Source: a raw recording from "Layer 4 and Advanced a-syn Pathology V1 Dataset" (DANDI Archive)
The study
Alpha-synuclein preformed fibrils, which seed Lewy-like aggregates, were injected into mouse primary visual cortex (V1), and neuronal calcium was imaged there in vivo months later. The collection follows layer 4 activity (Scnn1a-Cre:GCaMP8s mice, 3-6 months) and advanced pathology (Thy1-jRGECO1a mice, 11-13 months).

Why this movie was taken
It is one of many runs, a visual stimulation run (DG, read as drifting gratings) in a live Scnn1a-Cre:GCaMP8s mouse 6 months after injection. Whether it received fibrils or was a control is not stated; stimulus times are not stored. Two-photon GCaMP8s, mainly in layer 4 excitatory neurons, brightens when they fire and does not label aggregates. Left: fluorescence, fixed contrast. Right: same field, dF/F against each pixel's 30th percentile in this clip, 0% (black) to +110% (white); fine speckle is noise, embossed edges are tissue motion. The clip covers 0-59.6 s in 150 frames, each averaging 4 raw frames (about 0.4 s apart), excerpted from a longer run, so brief events are blurred. Frames were rigidly aligned (shifts up to 2 px) and smoothed. Spatial scale unknown; orientation may be rotated or mirrored.

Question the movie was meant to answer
During the visual stimulation run, which cells or regions change in calcium signal, if any, when, and how are any changes distributed across the field?

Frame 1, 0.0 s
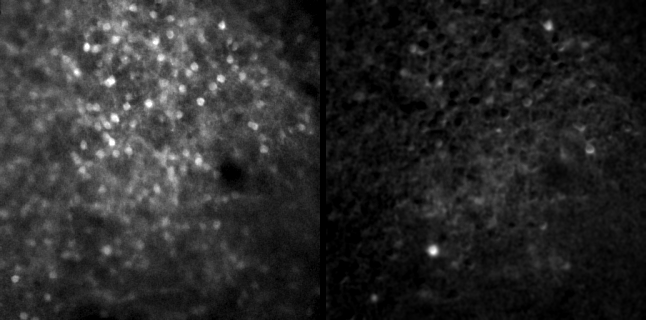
Layer 4 excitatory neurons are the main entry point for visual input to V1. Thalamic axons from the lateral geniculate drive them, they excite one another and the layers above, and local inhibitory cells, not labelled here, keep their firing sparse. Spikes open voltage-gated calcium channels, and GCaMP8s brightens as it binds the calcium. In mouse V1 generally, neighbouring neurons prefer different grating directions, so a drifting grating should recruit scattered cells rather than a patch. The run asks which cells respond; fibril-seeded aggregates could disturb that balance, but this animal's treatment is unknown and aggregates are unlabelled.

Labelled somata crowd one part of the field within a haze of neuropil (dendrites and axons), and thin out elsewhere, probably because of uneven expression or a tilted imaging plane. The dark round gap beside the dense group is probably a blood vessel.

At this moment the population is mostly quiet. One soma in the sparse region is strongly active, a few others are moderately raised, and most of the brightest resting cells show no dF/F rise, so their brightness reflects resting signal or expression rather than current firing. Neuropil below the dense group is weakly raised, possibly shared low-level input. Whether a grating is on cannot be told.

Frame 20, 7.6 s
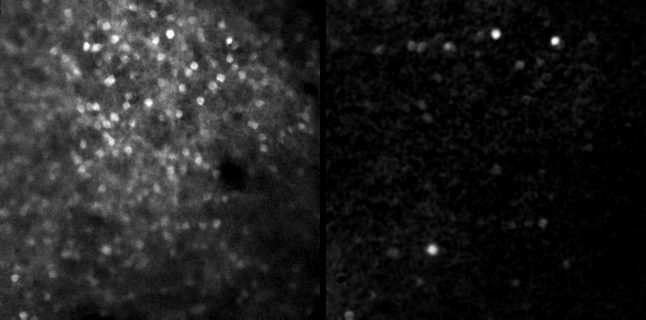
Layer 4 excitatory neurons take turns firing, each on its own schedule, while most labelled neighbours stay near baseline. A soma at the thin edge of the dense group switches on by 2.4 s and stays bright through 7.6 s; since GCaMP8s generally decays within about a second after brief firing, it is probably spiking repeatedly. Another, within the dense group, joins by 5.2 s and is still strong. Others fire briefly: one near the presumed vessel is bright at 2.4 s and nearly dark by 4.0 s, one in the dense group flashes around 4.8 s, and one is strong at 6.4 s but faint at 7.6 s. The sparse-region soma dims by 5.2 s, then recovers, so it was reactivated rather than continuously active.

This scattered recruitment fits neurons with different stimulus preferences, but spontaneous firing could look the same. Neuropil falls across the field at 0.4 s, rises at 2.0-2.4 s, sags again, then rises more strongly at 6.0-7.2 s and fades by 7.6 s. The tissue hardly moves during the second rise, so shared input, visual or arousal-related, is its likeliest source.

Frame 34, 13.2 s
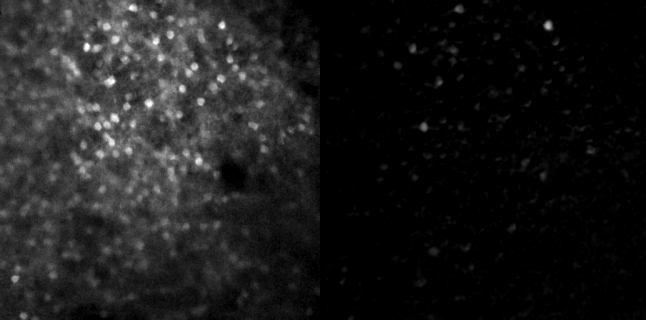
The active set turns over: the three neurons that dominated at 7.6 s wind down and different ones take over. The sparse-region soma and the two strong cells in and at the edge of the dense group fade unevenly and are weak or near baseline by 13.2 s. This takes seconds, longer than GCaMP8s decay alone should need, so their firing probably tapered off. By 10.0 s a soma close to the fading edge cell switches on and stays strong beyond 12 s, so it is probably firing repeatedly. Another, across the dense group, follows at 11.2 s, while a cell beyond the presumed vessel is active only around 9.6-10.8 s.

Close neighbours active at different times fit intermingled preferences, and the handover could reflect a new grating, but without stimulus times spontaneous turnover fits too.

Neuropil rises modestly at 9.6-11.2 s, between field-wide dips at 8.4 and 12.0-12.4 s. At 8.4 s it loses about a fifth of its signal, while steady bright somata lose only about 6% of theirs above the neuropil. Weaker illumination would have dimmed both alike, so a real lull in shared input is more likely. The dips come about 4 s apart, as earlier ones did, which hints at a regular drive.

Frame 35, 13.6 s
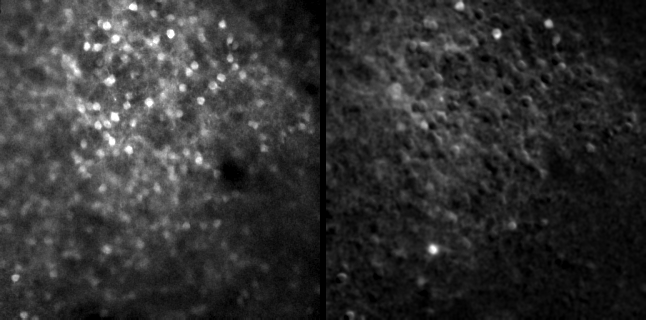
Two neurons switch on within about 0.4 s as shared input probably surges around them. A soma in the sparse region, the one active in earlier notes, goes from faint to the strongest dF/F in the field, and the upper dense-group soma that fired from 5.2 s brightens sharply again. Both rises are compact, fill the cell body and appear in raw fluorescence, so a burst of spikes is the likeliest cause. Two cells near the top, already active at 13.2 s, stay raised, so the new activity adds to the existing set.

Neuropil brightens by about a quarter, most within and beside the dense group and least beyond the presumed vessel, as expected if many labelled dendrites and axons received shared input. Many somata show paired bright and dark rims, so the tissue shifted sideways by about a pixel and the mouse may have moved; movement-related arousal can raise V1 activity. However, almost every bright soma also gains raw fluorescence and none dims clearly, so a loss of focus does not explain the rise. It follows the dip at 12.0-12.4 s, keeping the roughly 4 s rhythm of earlier rises, so a new grating is plausible.

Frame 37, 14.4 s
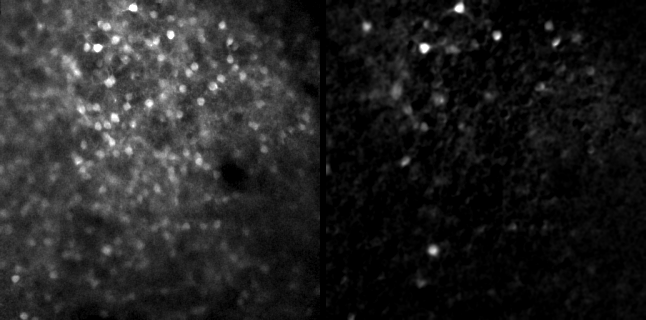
More layer 4 neurons join the active set while the field-wide signal subsides, so individual firing separates from the shared background. A soma in the upper dense group is near baseline at 13.6 s, bright by 14.0 s and among the strongest at 14.4 s. The cell at the top of the field, already active, climbs further, and both brighten in raw fluorescence, as expected from bursts of spikes. Two cells on the outer side of the dense group, one high and one low, become clear by 14.4 s. The sparse-region soma dims only slightly, while one upper cell fades. Most recruits lie in or around the dense group, where more labelled cells are available, but most neighbours stay quiet.

The neuropil loses about half of its rise within 0.8 s, although paired rims from the tissue shift are still present, so displacement alone does not set its level. A brief onset response to shared input, from a grating or arousal, fits better. The somatic responses outlast it, so these neurons probably kept spiking after the shared drive weakened.

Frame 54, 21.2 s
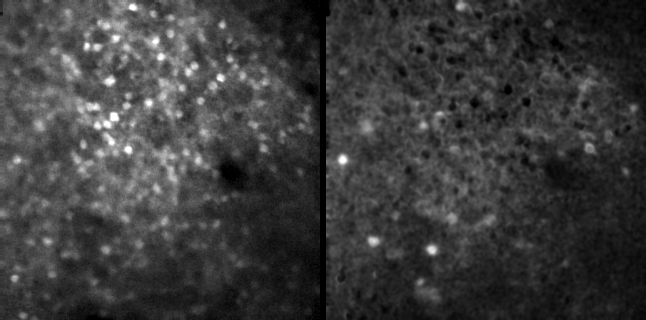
The active set winds down through a field-wide lull, then shared activity returns strongly at 21.2 s. The top cell stays active for about 7 s, weakening after 15.6 s and partly recovering at 20.0 s, while the strong upper dense-group soma is near baseline by 18.8 s. A mid-group soma peaks at 15.6 s and rises again with two close neighbours at 20.0 s, modestly, perhaps from common input or chance.

The near-black dF/F at 16.8 s means that most pixels sit at or below their own baseline, not that all firing stops. Neuropil has lost about 22% since 15.6 s but steady bright somata only about 10% above it, so a real drop in shared activity is likelier than weaker illumination. Such dips have recurred about every 4 s, with a shallow one at 20.4 s, as a repeating grating cycle would produce; in V1, neuropil follows gratings more reliably than somata do (PMC5519560).

At 21.2 s neuropil is about 22% above its 20.0 s level and most bright somata gain raw fluorescence too, so the rise is probably mainly activity. A few somata become dark holes, so some depth shift accompanies it. Two cells outside the dense group appear abruptly, and the sparse-region soma is strong again; all three probably fired.

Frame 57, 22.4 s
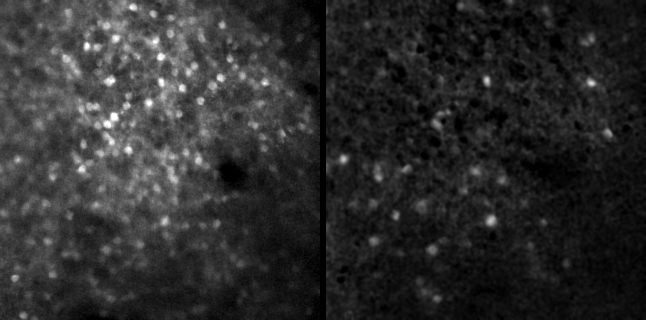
The active set spreads while shared activity eases from its peak: about ten scattered neurons are now modestly or strongly raised, while the three that dominated at 21.2 s decline. One soma at the outer side of the dense group and another inside it switch on by 21.6 s, and one below the group is clear by 22.0 s. All three stay bright at 22.4 s and brighten in raw fluorescence as the neuropil declines, so repeated firing is likelier than shared background. Weaker recruits appear along and below the group's lower edge.

The two cells that appeared abruptly outside the group dim but remain above baseline, as expected if calcium is decaying after a burst, though focus could contribute. The sparse-region soma stays fairly strong until 21.6 s, then fades. Neuropil falls only about a tenth from its 21.2 s peak and stays above its usual level, so shared input probably continues. About a fifth of the bright somata have lost raw fluorescence since 20.0 s, so a modest depth displacement probably hides some activity there. Near-synchronous recruitment fits a new grating or movement-related arousal, but the movie cannot separate them.

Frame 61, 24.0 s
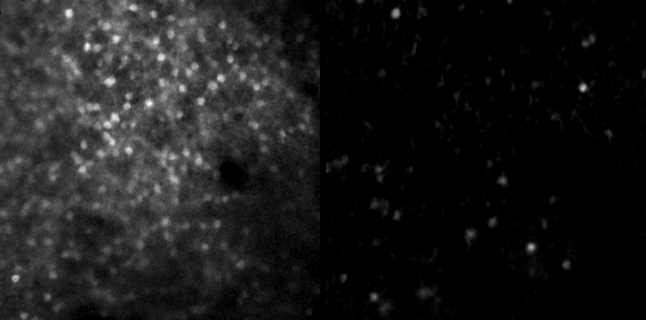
The active set turns over again, with several neurons recruited during a tissue shift before shared activity falls away. The strong cells inside and below the dense group fade from 22.8 s and are weak by 24.0 s, as expected if their bursts ended. By 23.6 s a soma at the top edge of the field switches on and fills in raw fluorescence, and a sparse-region soma below the vessel also brightens. Both stay high at 24.0 s, with a weaker cell nearby. On the outer side of the dense group, the peak moves about one cell over, probably as one neuron hands over to a neighbour, though displacement could contribute.

Dark somata at 22.8-23.6 s do indicate a depth shift, possibly movement of the animal: about a third of the bright somata are dimmer than at 20.0 s while neuropil is not. At 24.0 s neuropil falls steeply within 0.4 s. Steady somata lose less than the neuropil, and the fall comes about 4 s after the shallow dip at 20.4 s, so a periodic lull in shared input, as between gratings, is likelier than a change in illumination. The somata still standing out are the ones most convincingly firing on their own.

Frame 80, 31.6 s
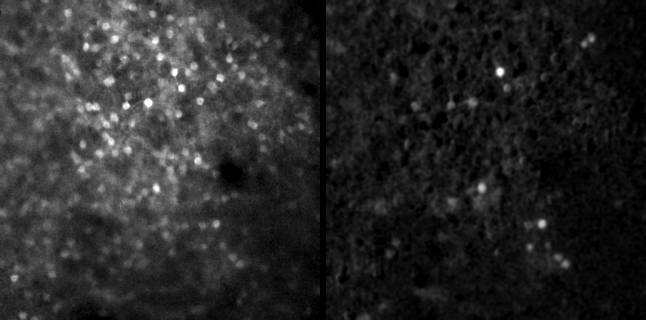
A small set of layer 4 neurons fires persistently after shared activity reaches its lowest point so far, at 24.4 s, and rebounds. The top-edge and outer-side cells that stood out at 24.0 s are gone or nearly gone by 25.2 s, while an upper dense-group soma switches on at 24.8 s. It dims somewhat around 27 s, then strengthens again and is still high at 31.6 s. Since GCaMP8s decays faster than this, it probably keeps spiking, perhaps in repeated bursts. A few earlier cells, such as the thin-edge soma, also lasted many seconds, so persistence is not new, but more cells now share it.

Others join in sequence: a soma below the dense group by 27.6 s, then one below the vessel by 28.8 s, both bright in raw fluorescence too. A close pair at the outer side, faint earlier, peaks around 29.2-30.4 s. Two mid-group cells peak near 28.0 s and linger weakly.

Neuropil below the dense group rises at 25.2 s and mostly fades by 26.4 s, leaving a local haze before the bright soma beside it appears, so out-of-focus cells may contribute. Around 28.4 s the expected dip is missing and neuropil stays nearly level, so the roughly 4 s rhythm is not perfectly regular.

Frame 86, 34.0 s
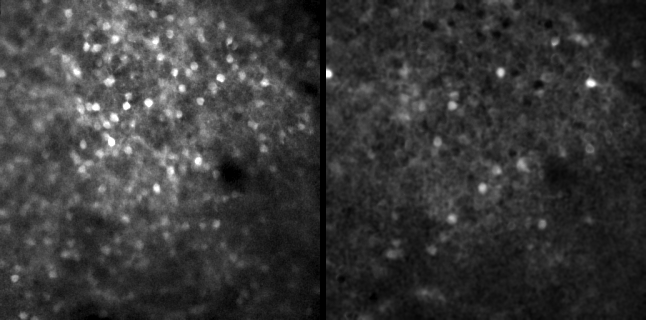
The layer 4 population shifts to a new active set as shared activity first drains away, then rebounds. One dense-group soma brightens at 32.0 s and decays by 32.8 s, as expected after a brief burst. Neuropil meanwhile falls about 16% by 32.8 s while steady somata lose only about 5% above it; a real lull in shared input fits better than weaker illumination, and the persistent upper dense-group soma stands out throughout.

From 33.2 s neuropil recovers and by 34.0 s is about a third above the dip, mostly around the dense group. Paired rims are weak and steady somata hold their contrast, so shared synaptic input is the likeliest cause. Mid-group neurons and cells beside the vessel join at 33.2-33.6 s, followed by one below the group. A soma cut by the field edge is strong by 33.6 s, and an outer-side soma fires abruptly at 34.0 s. The cell below the vessel weakens, and the outer pair drops out. A lull followed by near-synchronous recruitment repeats the roughly 4 s pattern of earlier cycles, as expected if a new grating appeared, although no stimulus record confirms it and arousal could add to it.

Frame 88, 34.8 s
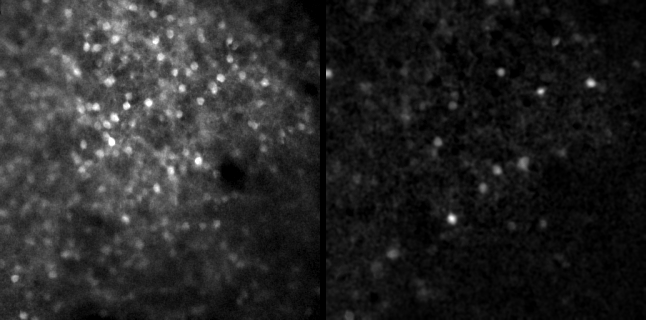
Individual layer 4 neurons keep firing as the shared signal eases, much as after the surge at 13.6 s. A soma at the outer side of the dense group, absent from dF/F at 34.0 s, is bright by 34.4 s and still strong at 34.8 s; it also appears in raw fluorescence, so a burst of spikes is likely. The neuron below the dense group climbs from moderate to the strongest signal in the field. Mid-group cells and those beside the vessel hold fairly steady, which suggests continued spiking.

Others decline: the persistent upper dense-group soma weakens to moderate, the edge-cut soma and cell below the vessel fade, and a close mid-group pair becomes faint.

Neuropil drops by about an eighth, mostly by 34.4 s, but stays above the level of the preceding lull. Since the somatic set and the neuropil part ways within 0.8 s, a brief onset response in shared input followed by sustained firing in selected cells explains both; a slight focus change could contribute.

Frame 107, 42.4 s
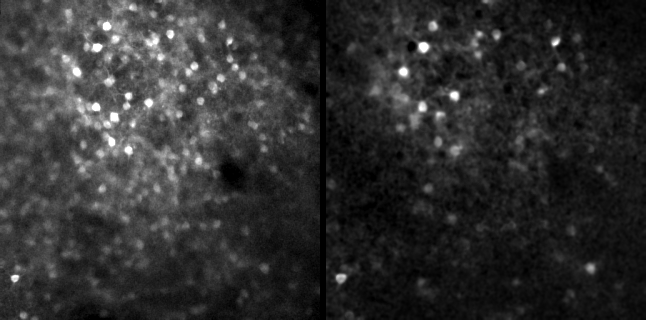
Layer 4 activity first drains to its quietest stretch of somatic firing so far, then rebuilds into one of the strongest and most clustered sets yet. Neuropil dips sharply at 36.4 s, about 4 s after the previous lull, and almost no soma stands clear of it from 36.4 to 38.4 s, even after the neuropil has recovered. The neuron below the dense group fades from 34.8 to 36.8 s and revives weakly at 37.6 s, and a close neighbour is active only around 37.2 s. If a grating was shown then, it probably suited few of these cells.

Recruitment is then staggered: a top soma with a visible process by 38.4 s, a mid-group soma by 40.0 s, and, after another dip at 40.4 s, several at 41.2 s on the flank facing away from the vessel. By 42.4 s several are near or above +110% and brighter in raw fluorescence, so sustained spiking is likely. Isolated cells in sparse tissue also join.

Neuropil rises mainly around that flank, so shared local input or recurrent excitation is plausible. A dark hole beside one very bright soma is either a neighbour quieter than usual or one slightly out of focus. The jump just after the 40.4 s dip fits a new grating.

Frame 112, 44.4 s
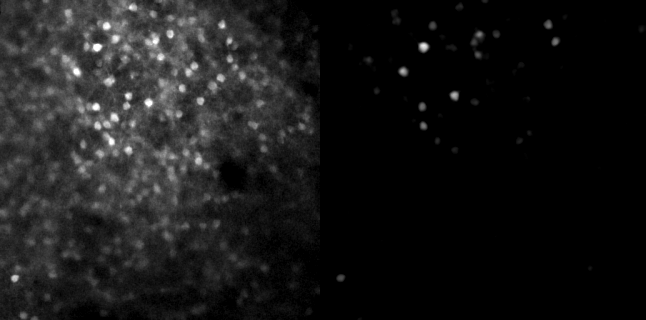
The strongly recruited layer 4 set narrows: a few neurons keep firing while their neighbours wind down. Three somata in the dense group stay bright throughout, so they are probably spiking repeatedly. Two flank cells below them weaken by 43.2 s, one nearly to background, as a close neighbour switches on and strengthens to 44.0 s, brightening in raw fluorescence too. On the outer side, one cell peaks at 42.8 s and weakens as another beside it rises by 43.6 s. The sparse-region soma near the field edge also peaks at 42.8 s, then declines. Such staggered timing fits neurons with their own response timing or adaptation, or spontaneous turnover.

The flank haze subsides, so its local input may have ended. Neuropil rises briefly and broadly at 43.6 s, then loses about a quarter by 44.4 s, turning dF/F almost black. Steady bright somata lose only about a tenth above the neuropil, and this dip again comes 4 s after the last, so a pause in shared drive, as between gratings, is likelier than dimmer illumination.

The dark hole beside the brightest soma persists to 44.0 s with few paired rims elsewhere, so a quieter-than-usual neighbour is as plausible as a depth shift.

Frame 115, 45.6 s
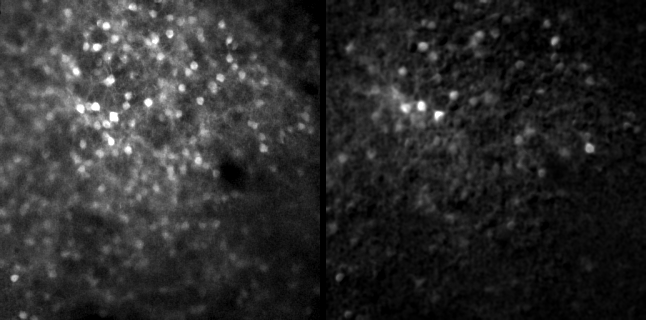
Three neighbouring neurons on the dense group's flank facing away from the vessel fire almost together as the set from 44.4 s winds down. The two strongest upper dense-group somata and the central one weaken steadily through 45.2 s, as expected if spiking is tapering off, and a lower flank cell fades into background. Between 45.2 and 45.6 s the flank trio jumps to strong dF/F and brightens in raw fluorescence. The middle cell was active and fading, so it is reactivated; the other two are new recruits. A cell beyond the vessel starts earlier, by 45.2 s, and strengthens.

Haze rises beside the trio, on the flank where it rose at 42.4 s, so shared local input or the cells' own processes are plausible. Embossed edges and a dark patch against one distorted soma show tissue motion, which may inflate the apparent synchrony. Neuropil has regained about a third since 44.4 s and steady somata only about 12% above it, so shared activity, not just illumination, has returned. Recruitment soon after a lull, about 4 s after the 41.2 s build-up began, suits the next grating of a regular series.

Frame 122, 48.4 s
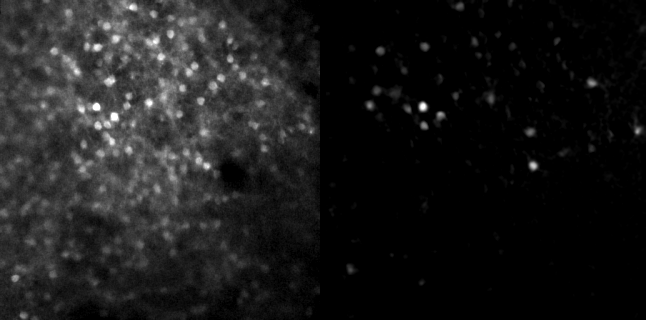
The flank trio keeps firing for different lengths of time, while new neurons join nearby and beside the vessel. The middle cell stays near the top of the dF/F range from 46.0 to 48.4 s, so it is probably spiking repeatedly. Its two partners hold to 47.2 s, then wind down, and the local haze fades with them, as expected if shared input weakened or their own processes quieted. Their persistence through changing background makes a purely motion-made response at 45.6 s unlikely.

A close neighbour of the middle cell climbs gradually from 47.2 to 48.0 s. A soma on the dense-group side of the vessel switches on abruptly at 46.8 s and stays strong, also brightening in raw fluorescence, as the cell beyond the vessel fades from 47.6 s. An outer-side soma peaks briefly around 47.6 s. These offsets fit different tuning or adaptation, or spontaneous turnover.

At 48.4 s neuropil falls steeply within 0.4 s, 4 s after the previous fall. Such regular timing points to shared drive pausing, probably between gratings, rather than a chance focus change. Somatic dF/F includes some surrounding neuropil, so the late declines are partly exaggerated.

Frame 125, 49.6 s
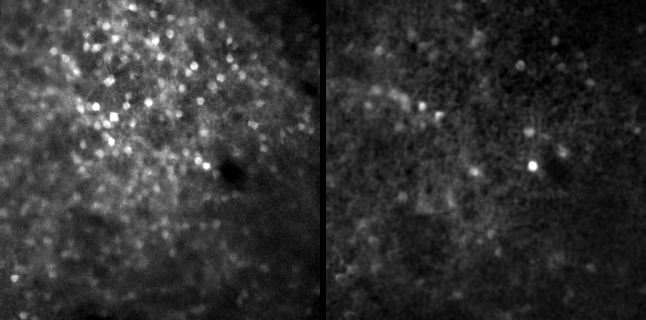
The neuron on the dense-group side of the vessel becomes the most active cell as the flank trio's long response winds down. During the lull, which lasts to 49.2 s, few somata stand clear of the neuropil, and the vessel-side cell falls to about half its strength, so cellular firing quiets along with the shared drive. At 49.6 s both return. The vessel-side soma jumps back to the top of the dF/F range, more than doubling above its surroundings within 0.4 s and brightening in raw fluorescence, so it is probably spiking anew. The trio's middle cell is weaker than at 48.4 s despite the higher background, and its lower partner is nearly lost, so their firing has probably tapered off. The third holds up better.

New signals appear abruptly at the dense group's lower edge and just beyond the vessel; the tissue also shifted, so either spiking or focus could explain them. Elongated haze beside the trio may be local input, active processes or cell bodies not yet resolved. Neuropil rises about 40% field-wide in one frame while steady somata gain only about 12% above it, as a synchronous return of input would produce. Its place in the roughly 4 s rhythm suggests a new grating.

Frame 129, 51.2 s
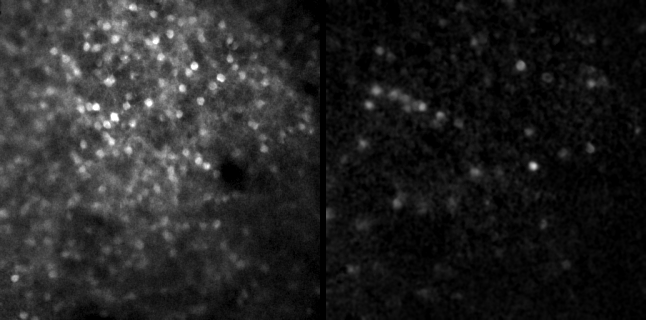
A chain of neurons on the flank facing away from the vessel fires together as the vessel-side cells wind down. By 50.0-50.4 s the elongated haze of 49.6 s resolves into several rounded somata, continuing the line of the flank cells already active, so neighbouring cell bodies supply much of that signal. Shared input or recurrent excitation could recruit them together, as could a grating or arousal.

The vessel-side soma stays strongest, easing only after 50.4 s. The lower-edge neuron peaks around 50.0-50.4 s and then fades over several frames, which supports a spike burst over a focus artefact at 49.6 s. An upper dense-group soma climbs to 50.4 s and holds, while an outer-side one emerges by 50.8 s.

By 51.2 s neuropil has fallen about 14% from its 50.4 s level to about the level typical of this movie, so shared input is fading rather than gone. Steady somata lose only about 4% above it, so dimmer illumination is unlikely. Two somata appear below the chain despite this, so they are either spiking or newly in focus.

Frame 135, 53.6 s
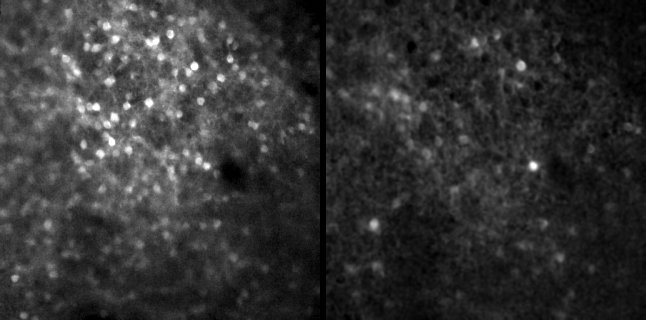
A neuron in the sparse region below the dense group fires strongly while the flank chain and the two dominant cells wind down. It switches on at 51.6 s, peaks around 52.0-52.4 s and also appears in raw fluorescence. Because it climbs as the background darkens, a spike burst is convincing. It stays strong to 53.2 s, longer than a brief burst should last, so it probably spikes repeatedly. A cell below it joins weakly around 52.4 s. The chain dims together over about two seconds as neuropil reaches a shallow low around 52.0-53.2 s, so tapering firing is likely.

At 53.6 s neuropil rises about a fifth field-wide within 0.4 s, most beside the chain. Nearly all bright somata gain raw fluorescence, so the rise is probably shared input; one upper soma stands out as a dark hole. The vessel-side and upper dense-group somata jump with it. The vessel-side cell doubles even relative to its surroundings, so it is firing again, as it did at 49.6 s. The repeat 4 s later fits a stimulus cycle that keeps driving this neuron, though stimulus times are unknown.

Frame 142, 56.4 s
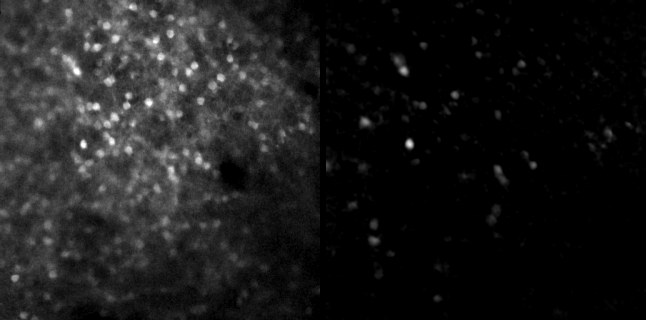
Layer 4 recruits a new set of neurons almost together, and several keep firing after their onset. By 54.0 s a lower-flank soma, an upper-flank soma and one below the dense group near the vessel switch on. All strengthen by 54.4 s as two mid-group cells join. They also brighten in raw fluorescence while surrounding neuropil changes little, so spike bursts are convincing. The lower-flank cell stays near the top of the range to 56.0 s, probably spiking repeatedly, while the one near the vessel fades. The vessel-side soma declines and the flank chain recedes, so this is another turnover. It follows just after the 53.6 s rise in shared activity, so a grating is a likely trigger, with arousal as an alternative.

At 54.4 s, strand-like haze joins the lower-flank soma, perhaps its own dendrites, and fades sooner than the soma.

At 56.4 s neuropil falls sharply and dF/F blacks out, 8 s after the fall at 48.4 s and so on the same 4 s beat. That favours a pause in shared drive over dimmer illumination, and the surviving cells are probably still spiking. One dark upper soma persisted from 53.6 to 56.0 s, so it may be a quieter neuron rather than one shifted out of focus.

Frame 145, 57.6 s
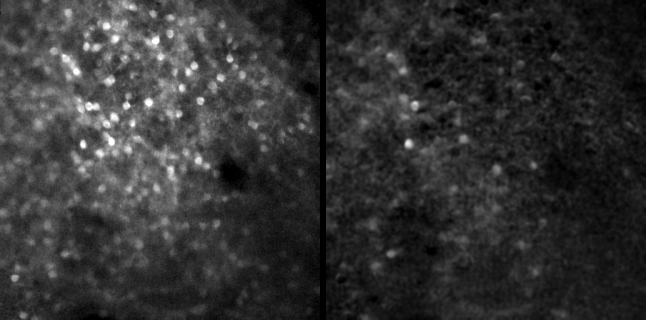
The lower-flank neuron of the 54.0 s set keeps firing while a few neighbours join as shared activity returns. It stands out through the lull, which lasts to 57.2 s, though weakened, and is still the strongest or nearly so at 57.6 s. More than three seconds after its onset, this outlasts GCaMP8s decay from one brief burst, so repeated spiking is likely. The upper-flank soma and its hazy partner persist but blend into rising neuropil, and an outer-side soma is nearly lost in it, so their firing has probably tapered off.

Between 57.2 and 57.6 s a flank soma between these two brightens sharply, and a mid-group cell and one in the sparse lower tissue strengthen more modestly. The mid-group cell rises clearly above its surroundings, so it is probably spiking. The flank soma's close neighbour vanishes beside a dark crescent, so tissue shift may contribute to that cell's change.

Neuropil jumps about 29% field-wide in one frame while steady somata gain only about 9% above it, and its excess lies along the flank. Returning shared input explains this better than recovered brightness, and the 4 s spacing from the 53.6 s rise suggests the next grating.

